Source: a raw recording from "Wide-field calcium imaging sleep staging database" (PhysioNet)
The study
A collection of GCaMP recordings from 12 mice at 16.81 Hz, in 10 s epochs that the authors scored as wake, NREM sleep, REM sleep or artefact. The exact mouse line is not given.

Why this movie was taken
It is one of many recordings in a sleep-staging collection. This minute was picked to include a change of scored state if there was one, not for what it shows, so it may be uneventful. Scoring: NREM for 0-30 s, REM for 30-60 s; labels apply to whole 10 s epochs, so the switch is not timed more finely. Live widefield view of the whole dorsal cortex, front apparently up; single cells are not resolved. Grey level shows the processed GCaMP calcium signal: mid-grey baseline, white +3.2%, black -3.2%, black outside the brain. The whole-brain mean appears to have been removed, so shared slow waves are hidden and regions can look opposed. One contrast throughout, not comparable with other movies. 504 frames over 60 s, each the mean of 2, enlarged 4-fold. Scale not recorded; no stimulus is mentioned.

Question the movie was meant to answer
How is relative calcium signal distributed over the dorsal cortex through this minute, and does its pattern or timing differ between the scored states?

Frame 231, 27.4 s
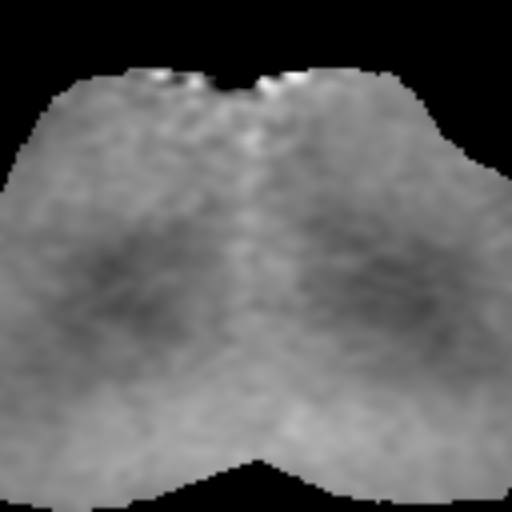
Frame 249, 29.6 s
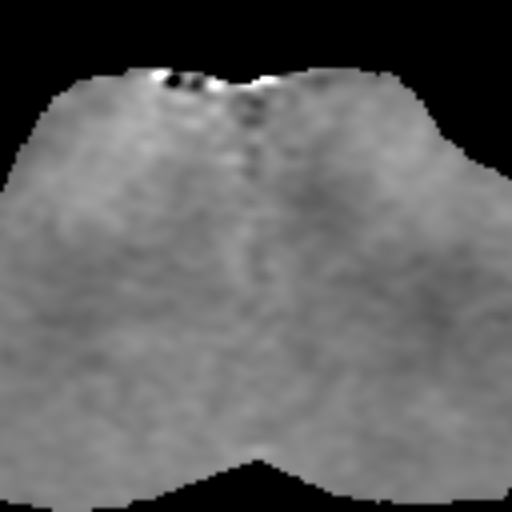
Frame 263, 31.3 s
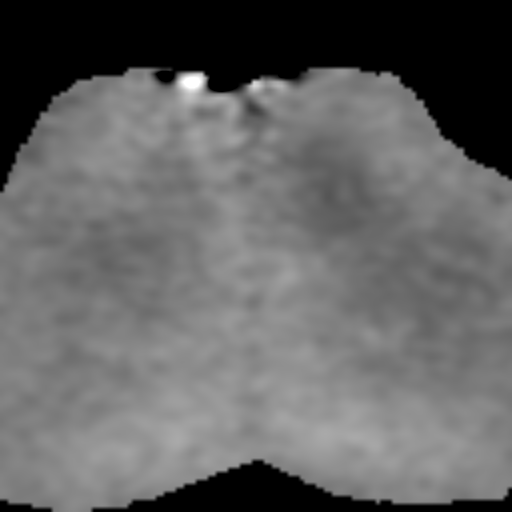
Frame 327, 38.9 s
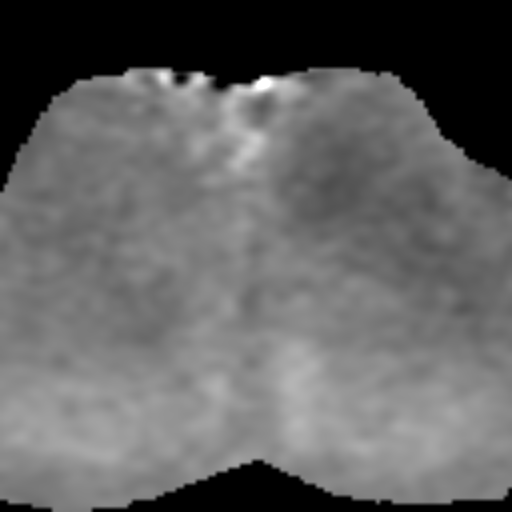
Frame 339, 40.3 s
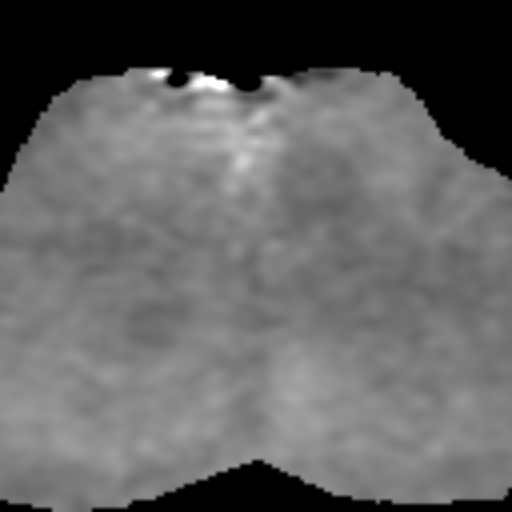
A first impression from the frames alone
The pre-REM and late-REM posterior-dominant phases are different network configurations. Seen: at 27.3-29.0 s the pattern has three zones: posterior cortex is high, central-lateral cortex is the paired low, and anterior-lateral cortex is above the mean. At 55.6-59.9 s posterior cortex is again high, but the paired low lies clearly farther forward, in cortex that was high in the first phase, and central cortex is near or above the mean. The early posterior excess crosses the midline without a break, whereas a low strip divides the late one. Inference: the first may be mainly a withdrawal of trunk, limb or whisker somatosensory drive, and the second a posterior recruitment with motor or orofacial suppression. Averaging visual cortex alone would merge two modes that could correspond to transitional or tonic versus phasic sleep.

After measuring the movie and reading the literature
Two different cortical maps around one REM entry
In one sleeping mouse the back of the cortex became relatively bright twice around the start of REM sleep, with the middle of each hemisphere dim the first time and the front-side cortex dim the second; one of two other recordings of REM entry showed a similar order, which slow random fluctuation could also produce.

Two tests speak against the strong form of this finding. Posterior-high maps in the two movies with a clear change do not split clearly into two modes (silhouette 0.35, null 95% point 0.32). Random series with the same spectra reach both opposite contrasts in 14-17% of minutes for this movie and 48-78% for Ms12. Tests that would identify the cause (EMG, EEG, atlas, reflectance, unremoved global signal) cannot be run.

What is seen is nevertheless real in the pixels. From 18-24 s to 27-29 s, central lateral cortex falls by 0.73% and posterior cortex rises by 0.62%, with anterior-lateral cortex unchanged. At 55.6-60 s posterior cortex is 0.99% above the preceding seconds, but now anterior-lateral cortex is 1.00% lower and central cortex slightly higher. The low zone's centre moves from row 72-73 to about row 45, and outside the posterior band the maps are anticorrelated (about -0.65) while each is reproducible. Both hemispheres agree. Neither pair averaging nor a front-back shift makes the difference, and one mean subtracted per frame cannot reverse anterior minus central (+0.91 to -0.88). Unknown per-pixel weights or blood signals could still contribute.

The early episode is not static: its anterior-central contrast slides from +0.89 to +0.04 over 28-38 s. Half the REM-scored seconds (15 of 30) resemble neither map. The midline strip is probably a vessel and does not separate the episodes.

Of two other NREM-to-REM movies, Ms12 shows a similar order: central falls near 32.6 s, anterior near 37.9 s. Ms6 does not. Even in Ms12 front-high, central-low cortex is already the NREM norm. The late map fills 20 of 20 REM-scored seconds of Ms8_fc5, but also all 10 NREM seconds and 12 of 30 wake-scored seconds, and is absent from REM-scored Ms7.

My reading (about 55%) is that central and anterior-lateral sensorimotor fields vary partly independently on slow time scales, so the region opposed to posterior cortex changes along a continuum. A true two-step REM entry is possible (about 20-25%; 2 of 3 transitions, one per mouse). Area names are inferred; reduced limb or whisker drive, orofacial suppression and tonic or phasic REM are untested.

The record reports no result, and its paper was not found. PMC9653484 already shows posterior dominance in REM, its rise beforehand, its phasic link and separate somatosensory components. What remains new is only the change of opposed region. Averaging posterior cortex alone would indeed hide it. Measuring the anterior-central contrast over many REM onsets, with the global signal kept, would decide.

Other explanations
1. A two-step REM-entry sequence of distinct states. For: Ms8 and Ms12. Against: Ms6, surrogates, intermediates, non-REM occurrences. Probability 0.25.
2. Residual haemodynamics. For: sleep drives large blood-volume changes (PMC7758068) and the midline strip looks vascular. Against, weakly: broad bilateral zones, and late t10-t90 of 1.3 s posterior and 2.0 s anterior, which vessels could also do. Cannot be excluded. Probability 0.15 as main cause.
3. Mean removal. A uniform mean per frame cannot reverse anterior minus central, but it can make a region look low when another rises. Per-pixel regression weights are unknown; late map plus constant explains R2 0.45 of the early anterior pattern with a negative coefficient, 0.47 adding a time-SD map, so simple rescaling does not produce it, but the true weight map was not available. Probability 0.05-0.1.
4. Movement. Front-back shifts do not align the maps; no independent registration of ratio data was possible. Probability 0.03.
5. Tonic versus phasic REM. PMC9653484 links stronger occipital pattern to phasic REM. Not testable here; half of the early map falls in NREM-scored time.
(1-4 overlap, and the best explanation is not exclusive of 2.)

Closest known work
- PMC9653484 (Nat Commun 2022; opened). Nearest known. SAME: global signal removed; REM dominated by occipital/RSP-high, somatic-sensorimotor-low map; REM-like maps rise in the 20 s before REM and also occur in NREM; several separate components (PC2 mainly somatosensory and higher in NREM, PC3 opposite; PC1, PC4, PC5 higher in REM); stronger occipital pattern in phasic REM. DIFFERENT: the transition is scored against one REM map with sensorimotor cortex as one opponent network. LEFT AS NEW: only the detail that the opposed low lies centrally in one posterior-high episode and anterior-laterally in another; not described in the text and captions read. Its somatosensory component being higher in NREM sits awkwardly with a central low in late NREM. Figs 3, 5, 6 and Supplementary Figs 4, 12, 13 might show related maps; not viewed.
- PMC7758068 (eLife 2020; passages opened): large haemodynamic changes in sleep; a confound.
- PMC13270127 (search result only; not opened): stereotyped brainstem population path into REM.

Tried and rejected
- Discrete two modes: silhouette 0.45 over three recordings (mixed with recording identity); 0.35 versus null mean 0.27, 95% 0.32 in two transition movies, autocorrelated samples. Not accepted.
- Transition-locked order beyond chance: surrogates 14-17% (main), 48-78% (Ms12). Not shown.
- Early map in Ms7 NREM as a full match: weakened after registration (r at most 0.46 or 0.62 by variant); bounding-box registration is crude.
- Late map as a REM-only marker: rejected.
- Midline continuity as discriminator: rejected.
- Front-back shift: no match.
- Duplicate frames: none. Pair averaging: all 17 single frames agree in sign.
- Atlas registration and global-signal restoration: not possible.

